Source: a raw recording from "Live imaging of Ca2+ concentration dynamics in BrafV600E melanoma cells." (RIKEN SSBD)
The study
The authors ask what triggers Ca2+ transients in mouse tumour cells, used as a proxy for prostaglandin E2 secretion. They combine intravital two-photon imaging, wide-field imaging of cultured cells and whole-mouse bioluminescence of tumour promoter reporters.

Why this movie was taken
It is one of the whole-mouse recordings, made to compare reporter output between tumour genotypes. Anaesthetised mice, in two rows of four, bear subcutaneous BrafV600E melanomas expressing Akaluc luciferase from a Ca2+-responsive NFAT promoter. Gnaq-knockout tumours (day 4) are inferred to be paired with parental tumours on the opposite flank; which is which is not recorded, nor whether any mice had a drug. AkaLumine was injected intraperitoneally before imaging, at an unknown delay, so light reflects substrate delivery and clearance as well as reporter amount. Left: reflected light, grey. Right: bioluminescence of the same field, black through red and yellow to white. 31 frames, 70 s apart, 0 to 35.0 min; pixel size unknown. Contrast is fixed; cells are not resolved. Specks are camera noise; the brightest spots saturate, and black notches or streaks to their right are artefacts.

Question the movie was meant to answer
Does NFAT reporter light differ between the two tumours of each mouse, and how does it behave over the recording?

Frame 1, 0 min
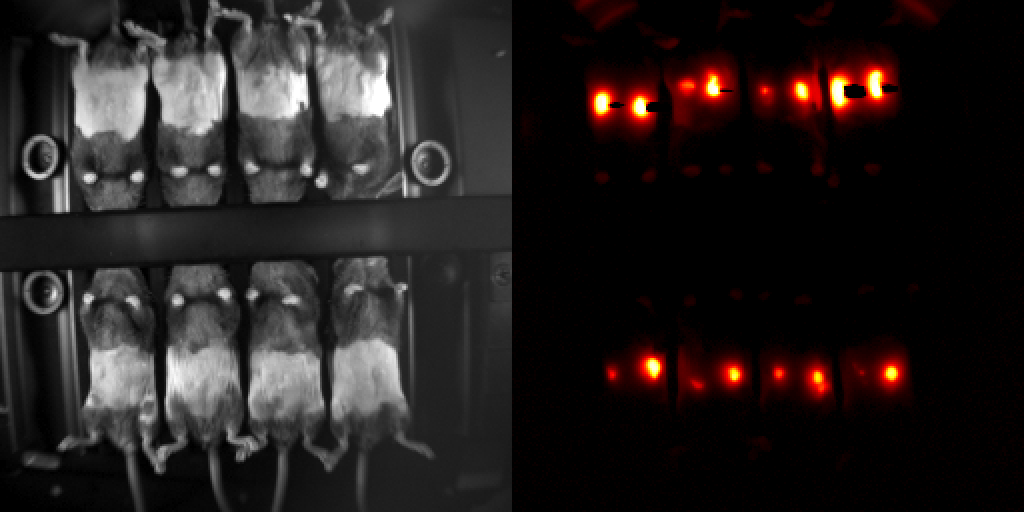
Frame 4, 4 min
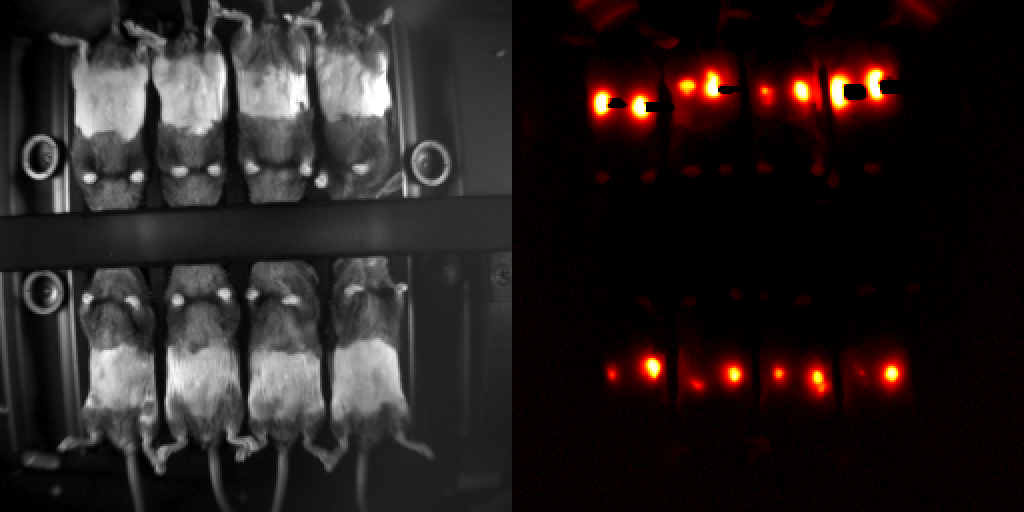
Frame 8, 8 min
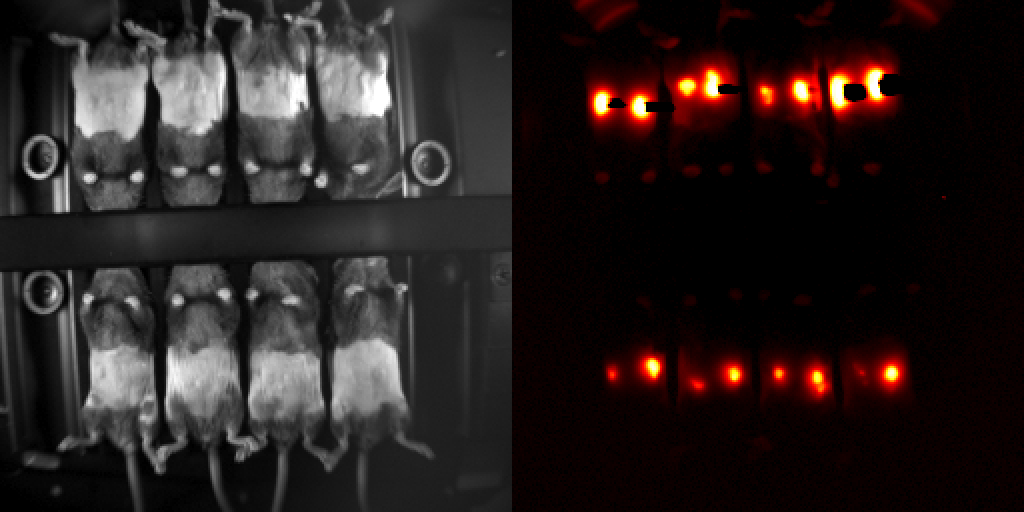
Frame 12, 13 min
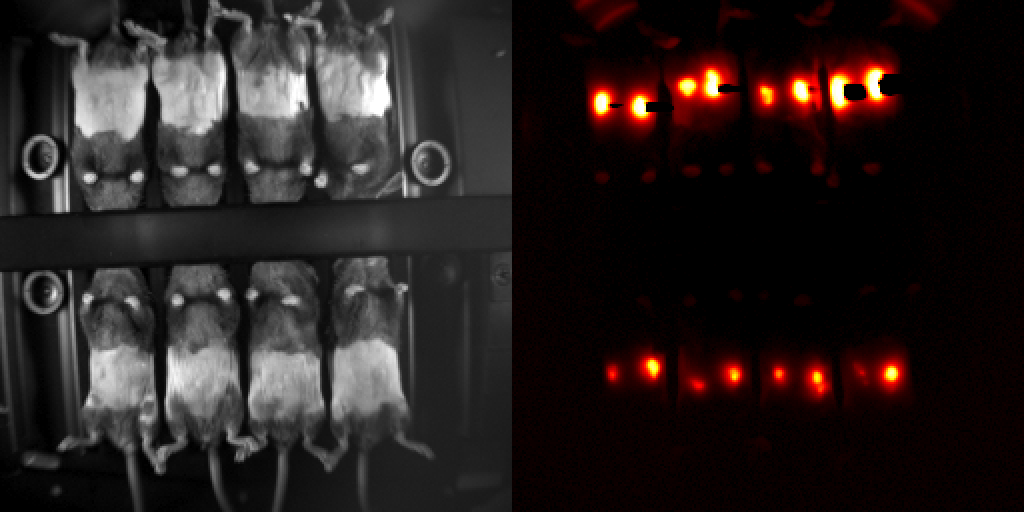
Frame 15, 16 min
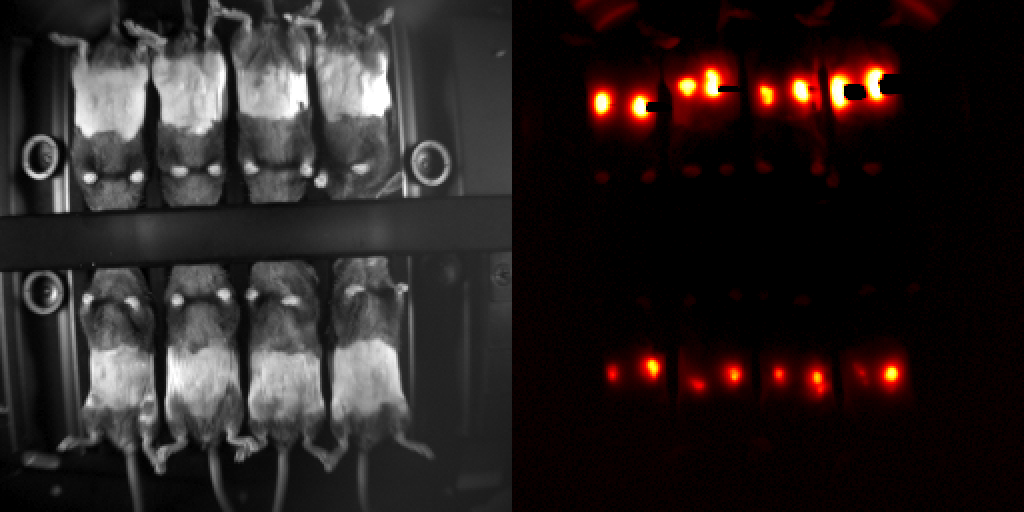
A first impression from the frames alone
The brighter tumour lies on the same camera side in every mouse that can be ranked, which means opposite anatomical flanks in the two rows. Seen: all four lower-row mice and the second and third upper-row mice are brighter on the image-right side throughout. The first upper-row mouse becomes readably brighter on that side from about 24 min. In the saturated fourth mouse, the tumour on that side ends with the larger bright area. Because the rows face each other, this is one anatomical flank in one row and the other flank in the other row, if both rows lie back up. Inference: independent differences in size or perfusion would rarely line up like this. The alignment suggests either that one genotype was deliberately placed on one camera side (counterbalanced or swapped between groups) or that a stage-fixed factor, such as body tilt, heating or light collection, favours that side. The notes used side only to say that genotype could not be assigned and did not treat the alignment as evidence of a systematic cause. It does not say which genotype is brighter.

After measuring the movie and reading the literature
Brighter tumour side is not fixed by stage
In six of eight mice the tumour nearer the right of the picture glows more throughout, but in a second recording on the same stage all four lower-row mice glow more on the left, so a fixed camera or stage bias is unlikely and the tumours' arrangement, which is not recorded, is the probable reason.

Which tumour has which genotype is not recorded, and the tests that would settle the cause (a flank list, rotated mice, a uniform light source) cannot be run here. What follows separates what is seen from what is inferred.

Seen: each mouse carries two melanomas whose luciferase light reports Ca2+-driven NFAT activity. In six of eight mice the tumour nearer image-right is brighter in all 31 frames, at every aperture. For the lower row this holds in 109 of 109 mouse-frames free of clipping. The first upper mouse is clearly right-brighter only late; some early measures favour its left tumour. The fourth cannot be ranked, and its integrated light favours the left. Both rows lie back up and head to head, so image-right is the right flank below and the left flank above.

The reader suggested deliberate placement or a stage-fixed factor. The companion recording speaks against the second. It was taken on the same, unmirrored stage, yet all four lower-row mice are brighter on image-left in 20 of 20 frames. Two of those mice are clipped in nearly every frame, but the 25 clean mouse-frames from the other two and one first frame all agree. This is one companion, with another knockout and an earlier substrate phase, so a condition that changed between sessions survives as a minor rival.

Inferred: tumours of different kind were implanted on a consistent flank within each lower row, and the flank differed between experiments (about 70%). Extending this to the upper row here is weaker (about 50%), since two mice support it throughout and one late. The companion upper row is ambiguous: peaks lean left in all three mice, integrated light does not. The reader's claim that the alignment would be rare also needs trimming. Once placement is fixed by row, two rows sharing a camera side is a coin flip, so counterbalancing is not shown.

Substrate delivery probably shapes the size of the gap. Two dim upper tumours rise 3- and 6-fold while their partners barely change, and lower-row right tumours fall to 21-47%. The nearest paper opened, PMC2910476, reports delayed light in young subcutaneous tumours and attributes it to immature vessels; PMC8803776 reports an early Akaluc peak after intraperitoneal substrate. A single-frame ratio is a poor measure of reporter amount.

Clipping and notches limit the upper row, but display scaling cannot reverse the ranks in the six mice. The source paper was not found. The finding is a layout observation with an ordinary probable cause. It says nothing yet about Gnaq.

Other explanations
1) Fixed stage, optics or heating bias to image-right: about 5%. The companion lower row contradicts it, but a condition that changed between sessions is not excluded. The ear control was inconclusive: upper-row R/L 1.35, 0.43, 1.77, confounded by spill and posture; lower-row ears at background.
2) Body tilt: about 4%. Tumour-to-edge distances differ by 3 px or less in 7 of 8 mice (U4 4 against 15 px, affected by shadow). In the companion some differ more: U1 13 and 7, U2 13 and 9, L2 4 and 14 px.
3) Side-dependent perfusion or substrate delivery: about 12% as sole cause, and likely a contributor. For: U2L and U3L rise 3.1- and 6.2-fold while partners change 0.88- and 1.31-fold, and gaps narrow in all six ranked mice from frame 1 to frame 31. Against: the order never reverses in those six over 35 min.
4) Chance: about 9%. If seven mice were independent, 2*(1/2)^7 = 0.016, but U1 is only partly rankable; one row of four gives 0.125; U2 and U3 agreeing is unremarkable. Once placement is fixed by row, agreement of two rows on one camera side is a coin flip.
5) Saturation or notches: cannot produce the main lower-row result, which holds in 109 of 109 clean mouse-frames; it prevents ranking of U4 and early U1.

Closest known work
Nearest opened: PMC2910476 (passages). Same: sequential bioluminescence of subcutaneous tumours shows that peak time depends on day, attributed to vasculature, and that early single time points mislead. Differs: D-luciferin, constant reporter use, no paired-flank side analysis. PMC8803776 (passages). Same: Akaluc light peaks early and drops quickly after i.p. AkaLumine. Differs: i.v. stromal cells; their later days behaved differently. PMC10945702 (passages): Ca2+ transients and PGE2; no hit for NFAT or Akaluc. PMC8760205 (not opened; abstract): Akaluc and Antares2 cells in contralateral fat pads. Left as new: only the side layout of these recordings, which is an experimental-design detail. A search on position effects found nothing direct.

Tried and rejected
Mirrored companion: rejected by fixtures. Ears as a light-collection control: inconclusive. Ranking U4: area, aperture and half-body measures disagree. Ranking the companion upper row: peak and integrated light disagree. Reflected light as a tilt proxy: main lower-row skin is dimmer on the right in all four mice (199/169, 210/184, 200/168, 180/169), but the upper row is brighter on the right in three of four, so it does not track the effect. Averaging or projection: frames are single time points and no projection was used; the display scale, gamma and my inversion of it (mean colour mismatch 6.6 of 255, mostly the black floor) affect ratios but not ranks, since raw values agree in the six ranked mice.

